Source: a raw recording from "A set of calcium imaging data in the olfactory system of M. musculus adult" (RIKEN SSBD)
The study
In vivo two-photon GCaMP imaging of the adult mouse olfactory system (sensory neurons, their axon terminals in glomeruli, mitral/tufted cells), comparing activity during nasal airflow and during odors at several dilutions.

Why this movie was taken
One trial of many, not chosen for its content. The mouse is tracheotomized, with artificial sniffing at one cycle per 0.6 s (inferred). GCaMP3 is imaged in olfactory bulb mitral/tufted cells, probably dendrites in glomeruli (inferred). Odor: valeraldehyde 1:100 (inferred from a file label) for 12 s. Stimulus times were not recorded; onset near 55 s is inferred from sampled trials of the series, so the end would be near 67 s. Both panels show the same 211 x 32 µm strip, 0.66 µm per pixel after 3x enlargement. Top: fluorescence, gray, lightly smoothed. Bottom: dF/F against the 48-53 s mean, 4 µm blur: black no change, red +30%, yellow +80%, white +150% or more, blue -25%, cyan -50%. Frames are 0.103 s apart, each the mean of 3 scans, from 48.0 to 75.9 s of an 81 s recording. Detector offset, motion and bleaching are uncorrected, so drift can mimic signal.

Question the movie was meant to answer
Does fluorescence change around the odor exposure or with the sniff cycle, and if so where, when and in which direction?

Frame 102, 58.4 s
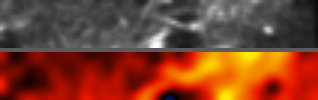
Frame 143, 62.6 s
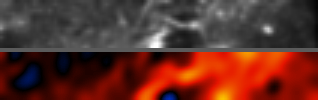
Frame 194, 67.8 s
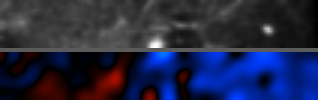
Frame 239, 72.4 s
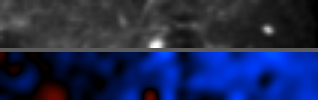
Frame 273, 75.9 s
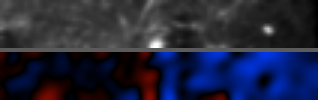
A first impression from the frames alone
Odor-driven tufts stop following the sniff after odor, while neighbouring tissue keeps following it. Seen: after the last odor pulse near 66.9 s, the tufts across the gaps nearly lose their roughly 6% pre-odor rhythm for about 2 s. Tissue around the oblique process keeps pulsing every 0.6 s at about 4%. By 75 s the lower tufts are back to about 4%. The notes found the same sequence in three other trials of this odor. Inference: the airflow-driven part of the signal is neural and is used up or suppressed by the preceding odor. Adapted sensory neurons, depressed terminals or lasting inhibition could each do this, and would make odor and airflow share a limiting step within a glomerulus.

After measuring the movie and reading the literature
After odor, its glomerulus briefly ignores airflow
For about two seconds after a 12-second odor, the strongly odor-driven part of one imaged strip of mouse olfactory bulb almost stopped pulsing with each artificial sniff, while a less odor-driven band beside it kept pulsing at 66-85% of its earlier strength, in all four trials of the same odor and place.

Mouse olfactory glomeruli pulse with airflow even without odor. The question was whether a 12 s odor makes the tissue it excited stop following the sniff while its neighbour continues.

What was not tested comes first. There were no blanks, other odors, airflow records or sensory-terminal movies, and all four trials come from one field. Cause and site are therefore inference.

The observation holds in 4 of 4 trials. At 67.6-70 s the upper tuft kept 4-14% of its pre-odor rhythm, the lower tuft 10-24% and the far right 15-24%, whereas pre-odor windows of equal length gave 70-131%. The band around the oblique process kept 66-85%, with its phase nearly unchanged. The band is thus reduced too, and after subtracting tissue on its left it keeps only 44-49% in two trials. By 73-76 s the lower tuft is at 57-75% and the upper tuft at 25-44%. The returning tuft rhythm is late, by 27-33 degrees in the lower tuft in all four trials; the band varies between -16 and +16 degrees.

Could processing have made this? Each frame averages three scans, which attenuates the rhythm equally before and after odor. The measurement uses the gray panel, so it avoids the dF/F blur; light smoothing mixes only near neighbours. The unknown detector offset cancels in amplitude ratios. Registration changes no ratio by more than 0.04, although trial 23 drifts about 1.2 pixels. Clipping is negligible. Axial drift is untestable.

The explanation is less secure. Mean fluorescence on the right falls below baseline, which fits lost ongoing drive. But the relation between odor response and lost rhythm depends almost wholly on band versus right side: it weakens from about -0.44 to -0.12 to -0.19 without the band, and the band itself responds 30-50% at odor onset. Indicator nonlinearity may exaggerate the loss: mean and rhythm recover together in the lower tuft and far right, though not in the upper tuft. A slightly weaker airflow could explain the shared part. I favour adapted sensory neurons (0.45) over bulb inhibition (0.3).

The source paper is probably Iwata et al. 2017 (reference seen); it could not be read and may plot this window. The nearest paper opened, PMC4585128, reports odor habituation over minutes, attributed to the periphery. New here, as far as open papers show, is a near-complete loss of the airflow rhythm for seconds in one region with a largely spared neighbour. It is a modest, repeatable case of post-odor adaptation or suppression.

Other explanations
1. Lasting bulb inhibition or hyperpolarisation of the mitral/tufted dendrites. For: dip below baseline and recovery over seconds fit equally well, and the signal is postsynaptic. Against: PMC8059884 found suppression usually accompanied by reduced glutamate input, in another preparation. 0.3 as main cause.

2. Depressed sensory terminals. For: the timescale is possible. Against: PMC4585128 found nerve-evoked responses intact after 30 s of odor, tested later. 0.1.

3. Indicator nonlinearity (less calcium, less visible rhythm). For: mean fluorescence fell, and in the lower tuft and far right the mean rises again together with the rhythm in 4 of 4 trials. Against: in the upper tuft the mean falls further in 3 of 4 trials (slight rise in trial 22) while the rhythm grows in 4 of 4. Probably exaggerates the loss; 0.1 as main cause.

4. Weaker airflow after the valve switches. For: the band's shared step to 66-85%; no airflow record. Against: it would need a different flow threshold for each region to spare the band and abolish the upper tuft. 0.05 alone; likely contributor.

5. Motion, focus, clipping, projection. Lateral drift reaches about 1.2 pixels (0.8 um) in trial 23 and is 0.7 pixel or less on each axis in the others, but registration leaves the result unchanged. Sniff-frequency shifts are at most 0.05 pixel. Axial movement cannot be tested; some focus drift remains possible. 0.03.

6. Residual odor saturating the tissue. Against: fluorescence is below baseline. 0.02.

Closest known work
Nearest opened: PMC4585128 (passages). In anesthetized GCaMP2 mice a 30 s odor reduces later odor responses for minutes, attributed to the periphery. Same: a preceding odor lowers later drive. What is left as new: the test stimulus is airflow, the loss is near complete and followed sniff by sniff, it recovers partly within 9 s, and an adjacent band is largely spared.

PMC8059884 (passages): mitral/tufted suppression below baseline usually comes with reduced glutamate. Differs: not shown as loss of the airflow rhythm after odor.

PMC13116878 (passages): basal glomerular activity depends partly on airflow-evoked sensory firing and differs between glomeruli. Differs: minutes, not the first seconds after odor.

PMC7378796 (passages): sniff-locked activity in sensory and projection neurons. Differs: passages read do not cover its loss after odor.

PMC3610170 (passages): mitral/tufted calcium with sniff records and habituation during odor. Differs: no such loss in passages read.

Not opened: Connelly 2015 (PMC4299258, unavailable) and Grosmaitre 2007, cited in a check for mechanosensation in sensory neurons; shared machinery with odor transduction is recalled, not tested.

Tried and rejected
Dose relation between odor response and lost rhythm: withdrawn as independent support, because it nearly vanishes without the band. Sniff-frequency motion as the cause of the spared band: rejected, about 60-fold too small for 0.04 pixel; registration agrees. Clipping: rejected, at most 0.09% of right-side pixels near black in 67.6-70 s. Stopped or shifted sniff: rejected by the band's phase; weaker flow not rejected. Left glomerulus as a control: rejected, pre-odor rhythm only 1.6-2.0%. Bright spot as a silent control: rejected, it carries 3.3-3.9% before odor, but its 1.1% or less afterwards argues against global flicker. Against the reading: subtracting tissue to the left leaves the band's rhythm at 0.44, 0.49, 0.73 and 0.78 of pre-odor in trials 21-24, so local sparing is only about half in two of four trials.

